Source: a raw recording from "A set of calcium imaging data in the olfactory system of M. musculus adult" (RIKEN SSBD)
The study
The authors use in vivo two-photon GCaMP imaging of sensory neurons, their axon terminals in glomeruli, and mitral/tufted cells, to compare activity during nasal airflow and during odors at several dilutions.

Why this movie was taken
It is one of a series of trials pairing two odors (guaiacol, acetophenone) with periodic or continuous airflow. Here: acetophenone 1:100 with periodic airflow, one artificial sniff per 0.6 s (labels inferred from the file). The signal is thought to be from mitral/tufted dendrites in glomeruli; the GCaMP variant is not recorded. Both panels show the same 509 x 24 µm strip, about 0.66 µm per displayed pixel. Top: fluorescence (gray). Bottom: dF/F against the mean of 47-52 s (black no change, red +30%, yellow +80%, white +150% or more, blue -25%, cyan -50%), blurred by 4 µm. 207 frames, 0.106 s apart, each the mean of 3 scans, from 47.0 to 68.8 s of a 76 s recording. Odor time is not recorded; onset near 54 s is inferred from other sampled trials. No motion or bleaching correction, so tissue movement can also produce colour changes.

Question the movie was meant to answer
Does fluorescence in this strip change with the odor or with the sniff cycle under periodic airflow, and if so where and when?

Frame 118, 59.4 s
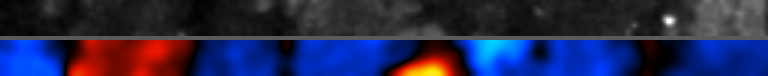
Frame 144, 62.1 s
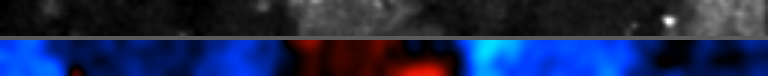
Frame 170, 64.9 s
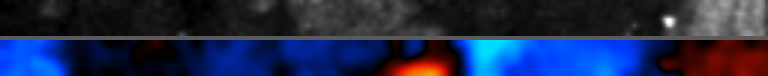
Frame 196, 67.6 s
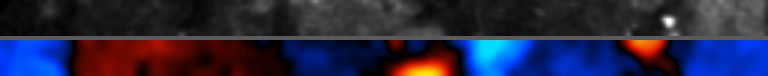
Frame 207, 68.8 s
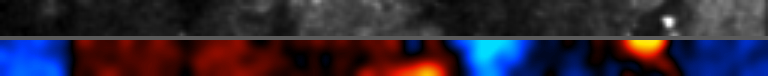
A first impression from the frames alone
The small patch keeps cycling after odor but at nearly the opposite sniff phase. Seen: during odor the patch rises with the end glomerulus (57.9 s). From about 61.7 s it is high when the end glomerulus is low (64.9, 67.6 s) and lower when that is high (65.0, 65.6 s). It hardly cycled before odor. The notes put its peaks at about +125% at 61.7 s, fading to about +55-70% by the end. The summary reports that a repeat trial agrees and that continuous airflow gives no post-odor cycling. Inference: a sensitive receptor may detect acetophenone desorbing from mucosa or tubing in the late or reverse part of the air cycle, or inhibition tied to the early phase may now gate it. Phase reversal without a change in air period is not explained by the background.

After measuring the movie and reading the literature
After odor, response flips to opposite sniff phase
In two of two repeat trials in a mouse's olfactory bulb, a patch strongly driven by acetophenone kept pulsing for at least 7 seconds after the odor ended, but half a sniff cycle later than before; this was not seen in the one trial with continuous airflow, and its cause is untested.

A small patch at the strip's lower edge, probably part of one glomerulus, scarcely follows clean artificial sniffs and responds vigorously to acetophenone. Does it really pulse at the opposite sniff phase once odor ends?

Yes, in both trials available. During odor the patch peaks together with the border glomerulus, drifting up to 0.1 s late. After offset it falls nearly to baseline, makes one small peak, then resumes large ones. All 24 of those (12 per trial) come 0.30-0.34 s after the border glomerulus peak, half of the 0.6 s cycle, while the border glomerulus keeps its own phase. Both the gray and the colour panels show it. It is confined to the patch, and bead movement is under half a pixel. Averaging three scans per frame could not reverse one region relative to another in the same frames.

It needs recent acetophenone and, in the one trial that tests this, interrupted air: with continuous air the odor drives the patch about as strongly but nothing follows, and after three guaiacol trials there is no comparable rhythm. The reversal is not private to the patch. Two of eight other regions, sniff-driven before odor, come back late near antiphase in both trials, but not after guaiacol. Two bright glomeruli keep their phase.

What causes this is untested. I put first, at about 45%, leftover acetophenone that reaches receptors in the pause or backflow and is swept off by each clean pulse. That explains the fixed delay, fading size and lack of signal in continuous air. The leftover odor may be in tubing, which would make this a delivery effect. Several things count against it: G1, strongly driven by odor, has only weak after-cycling with little phase change; the other two regions flip only late; and the patch falls, rather than rises, across the gap where the border glomerulus shows no pulse.

The main rival, about 35%, is that airflow-locked inhibition confines an odor after-effect to the off phase. Respiration is known to gate sensory-driven mitral/tufted firing away from its own phase (PMC5179112), the nearest paper opened. What remains as new is the switch of one odor-driven patch from in-phase to half-cycle after odor. Longer latency at falling concentration fits less well, since the lag stays fixed while peaks nearly halve.

The record does not mention it, and the likely source paper, Iwata and colleagues 2017, could not be read. Limits: one field, two positive trials, one continuous-air control, no airflow or odor trace, display-scaled amplitudes, and no reliable pre-odor phase for the patch.

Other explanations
1. Circuit gating, about 35%: airflow-locked inhibition or rebound confines an odor after-effect to the off phase. For: G2 and G5, sniff-driven before odor, reverse while G3 and G6 do not; continuous air could hold inhibition on; respiration is known to gate sensory-evoked mitral/tufted firing outside the phasic firing period (PMC5179112). Against: the patch falls to near baseline at 60.97 s at much the same rate in both airflow modes, then regains large peaks.
2. Delivery artefact (valve dead volume, back-leak in the off half-cycle): a form of the best explanation, perhaps half of it. A simply contaminated inflow predicts an in-phase signal and a residue in file 89; neither is seen.
3. Weaker odor with longer latency, about 12%. For: lag drifts to about +0.1 s late in the odor. Against: it then jumps and stays at 0.30-0.34 s while amplitude falls.
4. Motion or focus, under 3%: bead movement under 0.5 px, though it rises somewhat in file 91. The saturated bead gives no brightness focus check.
5. Spill-over, under 3%: amplitude peaks inside the patch and neighbour G3 keeps +0.07 s.
6. Projection, averaging or excerpting, under 2%: each frame averages 3 scans, 5.7 frames per cycle, which blurs but cannot reverse one region relative to another in the same frames. The strip cuts the patch, so the rest of that glomerulus is unseen. The excerpt ends at 68.8 s, so duration is a lower bound. dF/F scaling cannot create it, since gray and colour panels agree.

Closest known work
PMC5179112 (opened, passages), nearest: light-evoked mitral/tufted activity is gated to periods outside respiration-driven firing, shifting activity across the cycle. Same: airflow rhythm moves sensory responses to another phase. Differs: light stimuli during respiration; the passages describe no after-odor switch. Left as new: one odor-driven patch cycling in phase during odor and at half a cycle afterwards.
PMC13066794 (opened, passages): inverted, persistent OFF responses in mouse bulb and locust. Differs: mostly separate ON and OFF ensembles; no sniff-phase reversal in passages returned.
PMC6397952 (opened, passages): mitral/tufted responses to sniff-to-sniff concentration falls, acetophenone among odors. Differs: spike counts, no half-cycle shift seen.
PMC9008203 (opened, passages): review assigning orthonasal input to inhalation and retronasal to exhalation.
PMC3626767 (opened, passages): glomerular maps with odor delivered retronasally; no residual-odor result found.
PMC3027679 (opened, passages): simulated nasal airflow in rat; no post-odor switch found. PMC6597857 (opened): no relevant passage. PMC3578271 (abstract only): offset responses in juxtaglomerular cells.

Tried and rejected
Motion (bead centroid); spill-over (amplitude and phase profile); change of period; general late-trial change (guaiacol G2 and G5 flip in 0 of 24 windows); simple contaminated airstream (file 89); graded latency; gamma or display artefact (lower panel agrees). Failed or weak: bead brightness as focus check (saturated); sine-fit lag (+0.32 s, written as -0.28 s) and peak lag agree, but the patch's pre-odor lag is unstable (0.09-0.47 s across windows, often nearer antiphase than in-phase), so no pre-odor phase is claimed. Other dilutions, terminal imaging and a further literature search (limit reached) were unavailable.

